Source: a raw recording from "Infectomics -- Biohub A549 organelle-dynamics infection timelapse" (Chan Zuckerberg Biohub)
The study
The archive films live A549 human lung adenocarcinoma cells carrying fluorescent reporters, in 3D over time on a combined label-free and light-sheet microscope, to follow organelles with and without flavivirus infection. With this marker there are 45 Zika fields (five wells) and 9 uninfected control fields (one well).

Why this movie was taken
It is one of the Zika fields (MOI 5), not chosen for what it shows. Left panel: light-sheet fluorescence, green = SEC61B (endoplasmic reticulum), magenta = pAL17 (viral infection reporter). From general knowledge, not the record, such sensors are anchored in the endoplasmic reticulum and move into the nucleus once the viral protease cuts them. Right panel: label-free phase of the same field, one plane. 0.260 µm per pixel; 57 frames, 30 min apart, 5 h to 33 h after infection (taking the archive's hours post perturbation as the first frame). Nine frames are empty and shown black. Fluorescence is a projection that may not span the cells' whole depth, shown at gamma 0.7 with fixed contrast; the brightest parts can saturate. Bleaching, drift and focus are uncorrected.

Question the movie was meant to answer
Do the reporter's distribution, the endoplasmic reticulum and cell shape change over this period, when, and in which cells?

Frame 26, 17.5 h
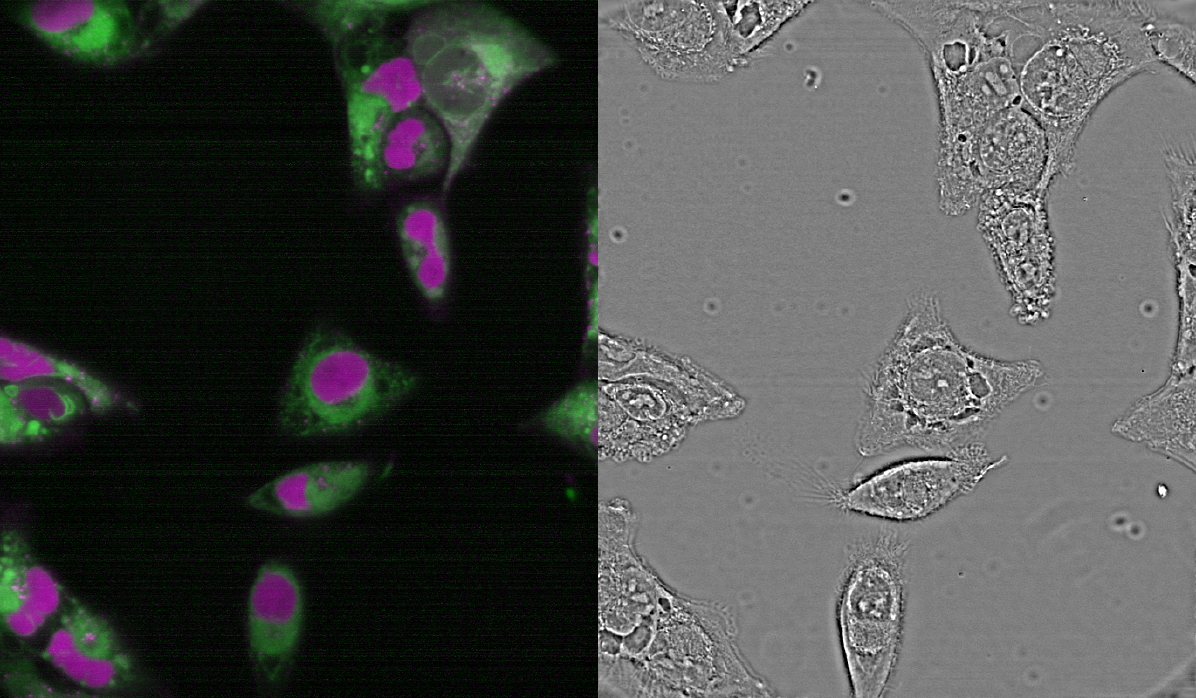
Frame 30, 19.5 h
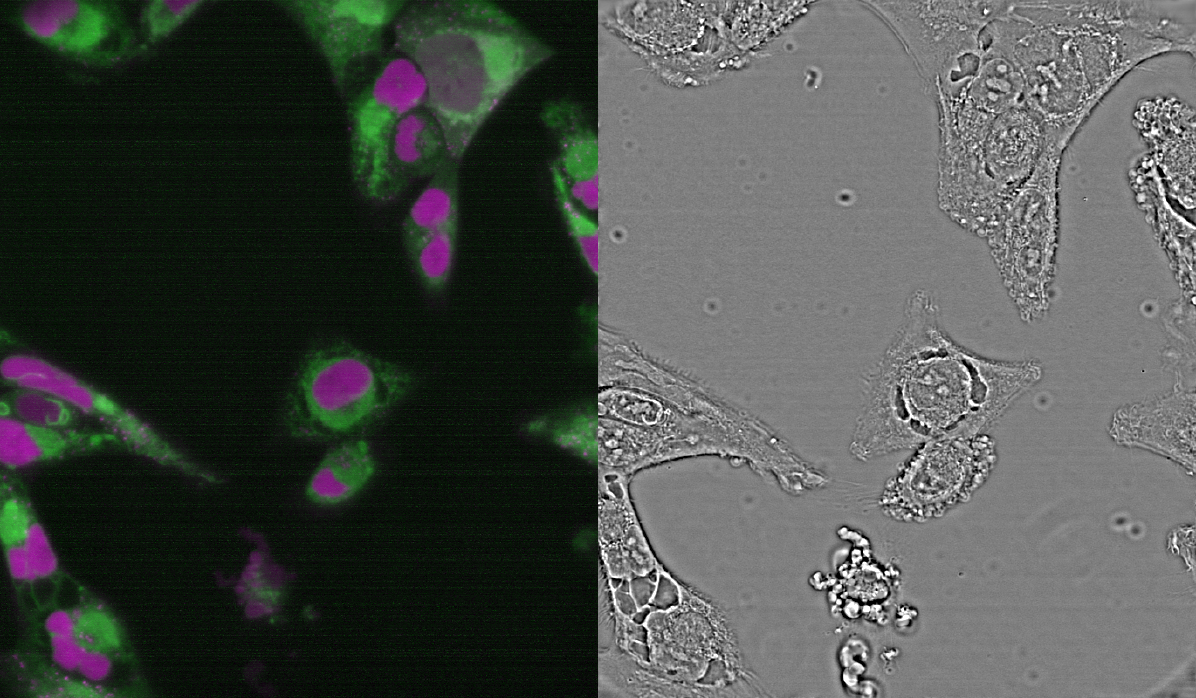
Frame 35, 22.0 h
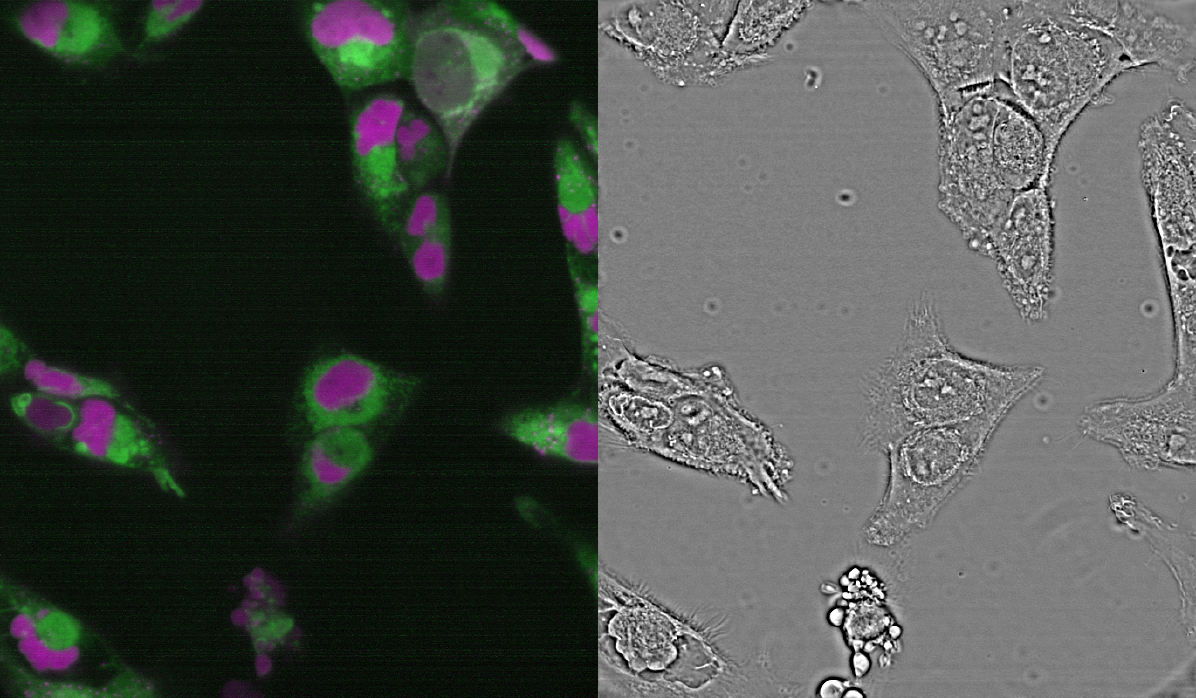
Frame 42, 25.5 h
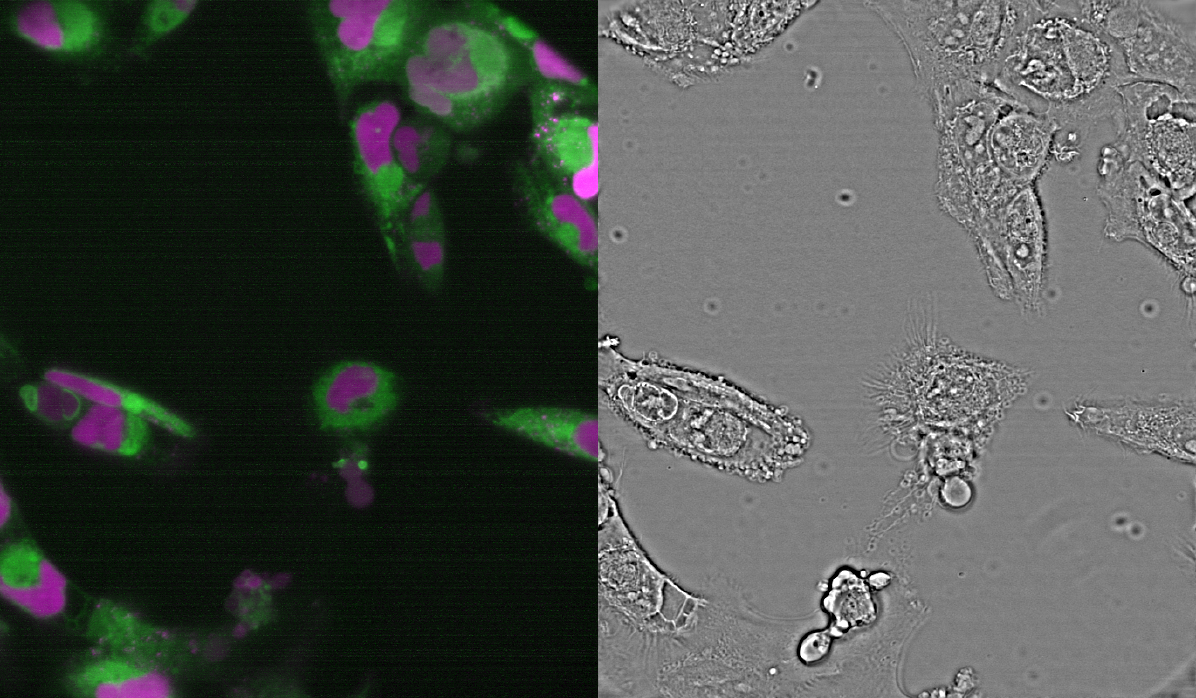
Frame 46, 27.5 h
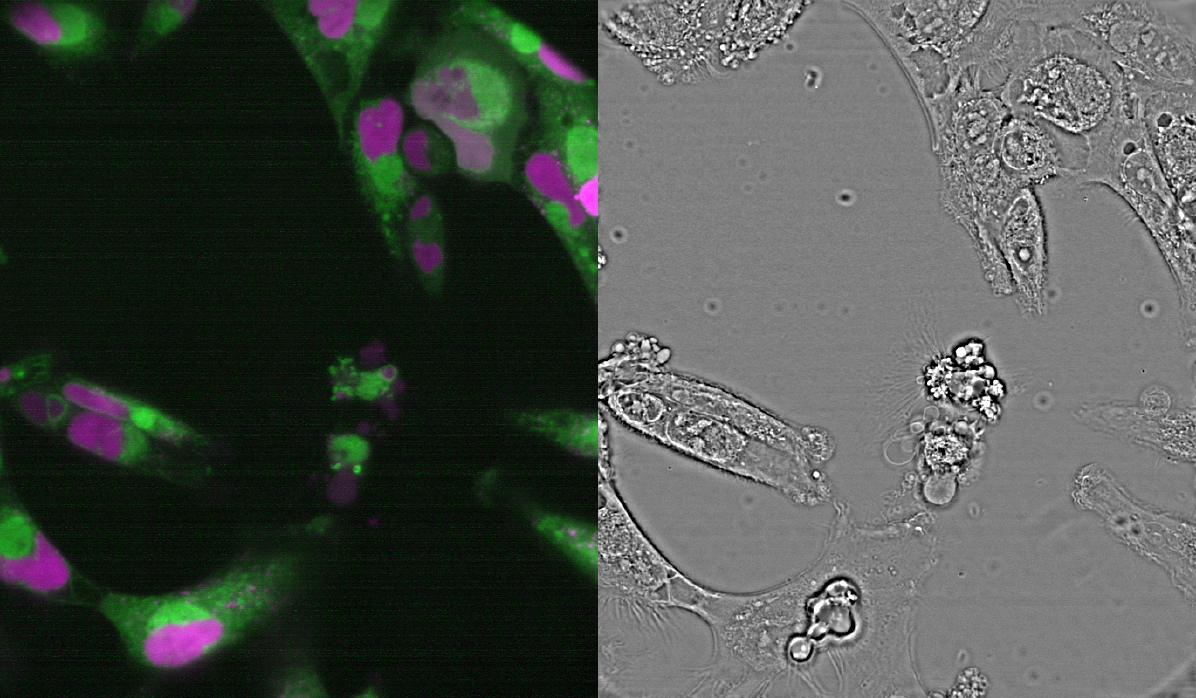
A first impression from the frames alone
Stable closed SEC61B loops and rings at both poles of one nucleus, in place of the rounded ER mass seen in other cells. Frames: at about 16 h a folded SEC61B loop appears against one side of the nucleus. It becomes a C shape and by 26.5 h a closed ring around pAL17. A smaller pair of rings sits at the opposite pole, and rings are still there at 33 h. This cell shows no large rounded ER mass, its nuclear pAL17 is dimmer than its neighbours' and it survives. Inference: this could be an alternative outcome of ER remodelling, such as stacked or wrapped ER, envelope-derived membrane enclosing nuclear lobes, or organised smooth ER caused by SEC61B overexpression. A link between low reporter and rings rather than a mass would be new, but this is one cell.

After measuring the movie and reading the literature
Rare ring-shaped ER bodies beside one nucleus
In two cells, one in each of two of the four Zika-exposed fields examined, the endoplasmic reticulum formed bright small rings instead of one rounded lump; no convincing example was seen in two uninfected fields, and whether the virus causes them is untested.

Untested first: no z-stack, electron microscopy, viral-protein or ER-stress stain was available, so what the rings are made of and whether infection causes them is open.

Many cells in this Zika field gather their ER into one bright rounded mass against a dented nucleus, the known Zika pattern (PMC8699624; PMC10754076). One cell at the left edge does something else. From about 16 h a bright SEC61B loop grips its nucleus; at 16.5 h it is a closed ring with two tails, and later a pair of similar bodies lies at the opposite pole. Rings are present until 33 h, and the cell survives while a neighbour dies. Matching outlines in the label-free image show the bodies are real.

The first reader joined two things. The large C that seems to close around reporter at 26.5 h encloses a nuclear lobe: reporter inside is 11.5, against 12.4 in the nucleus and 3.6 outside. Lobed or creased nuclei also occur in uninfected cells. The small polar bodies have SEC61B-rich rims, centres dimmer but above the cytoplasm, and reporter below nuclear level. I read them as wrapped or stacked ER, at about 45%. Projection could not invent the rings, but it can fill hollow centres with out-of-focus rim light, so vacuoles or swollen cisternae remain close rivals, although vacuoles in an A4 cell look dark inside.

The count is two cells, in two of four Zika fields. In A3 one cell develops several brighter rings from a small spot. B3 and A4, and two control fields from a single well, gave no clear case. The ring detector missed many visible rings; outside the A3 cell its numbers do not separate Zika from control. Control SEC61B is as bright or brighter, which argues against overexpression alone, though the target read fairly bright at one early frame.

The low-reporter link is not supported. The A3 ring cell has almost no pAL17, so it may lack the reporter and its infection cannot be read; the target's dim nuclear signal does not prove infection either, as control nuclei are also dimly labelled. Other dim or reporter-negative cells have no rings.

Sec61-containing whorls under ER stress (PMC8026990, abstract only) and OSER/karmellae (PMC8430881, opened) are in print. What remains new is a live record of small multiple ER rings in two cells of Zika-exposed wells: a new case of a known kind. A count over all 54 fields with z-stacks would decide whether it belongs to infection.

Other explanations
1. Nuclear lobe or envelope fold: about 80% for the large C (lobe pAL17 near nuclear); lobed and creased control nuclei exist. Against: SEC61B inside the lobe is 9.1 versus 3.9 in the nucleus, so ER overlies it. Less likely for the small bodies (lower pAL17, bright SEC61B); micronuclei wrapped in ER are not excluded.
2. Dilated ER or vacuole ringed by ER: about 35% for the small bodies. Vacuoles in an A4 cell look dark inside, unlike these, but projection blur weakens that comparison.
3. SEC61B overexpression alone: about 20%. Against: control foregrounds are as bright or brighter (frame-5 75th percentile 50 and 40, against 35 in both ring-bearing movies) with no convincing rings. For: at frame 10 the target's cytoplasm read 37.5, between the movie's 75th and 90th percentiles (31.7, 45.1 at frame 12), though 17.8 at frame 12. Per-cell expression was not tracked.
4. Low reporter linked to rings: about 5-10%. 2 of 2 ring cells are low, but the A3 one reads 1-2, near background, and may lack the reporter; at least two dim nuclei in the main movie (pAL17 about 18-22, still brighter than the target) and several reporter-negative A3 cells have no rings.
5. Bleed-through giving the pAL17 in the main rings: excluded, since A3 rims of SEC61B 60-77 carry pAL17 of about 1. The small pAL17 peaks at some rims then fit uncut reporter in ER membrane (inference).

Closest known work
Nearest opened: PMC8699624, fixed cells: Zika condenses ER into one juxtanuclear viroplasm, toroidal in 60% and spherical in 19% of infected cells at 24 h, with a bean-shaped nucleus. Same: ring-like ER by a deformed nucleus. Differs: one large compact torus, not several thin-walled 3-4 µm rings. Left as new: only the live time course of small multiple rings in two cells.
PMC8430881 (opened): OSER whorls, lamellae and perinuclear karmellae from HMGR membrane-domain expression in plants; dynamic, reversible. Differs: plant cells, overexpression, no virus.
PMC8026990 (abstract only): Sec61-containing ER whorls under strong ER stress, PERK-dependent; closest in kind, not opened.
PMC10754076 (opened in passages): live ER clusters converging on a perinuclear main compartment, as in the neighbours; no rings in the passages read.
PMC9640912 (opened in passages): live ER-anchored protease reporter in dengue; perinuclear ER signal rises with nuclear reporter; no rings in the passages read.
PMC5915449 (opened in passages): Zika membranes by EM; no such rings in the passages read.
PMC7708840 (abstract only): Zika tubular matrix in central ER.

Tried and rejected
A matched filter for small closed SEC61B rings, odd frames, six movies. Hits from frame 23: main 4, all the target; A3 17, of which 16 are one cell; B3 0; A4 2 (weak membrane loops); controls 1 (speckled texture) and 0. It is insensitive: it found the plainly visible target rings in only 4 frames, and A4's 2 hits are close to the control's 1, so the count apart from the A3 cell does not separate infected from control. Before frame 23 it passed one more hit each in main, A3 and B3, not inspected. Eye review of the other movies used sampled frames, so brief rings could be missed. A sixth movie (B2) could not be opened. Automatic nucleus segmentation merged neighbours. Searches for nuclear deformation in Zika and virus-induced ER rings gave nothing closer.

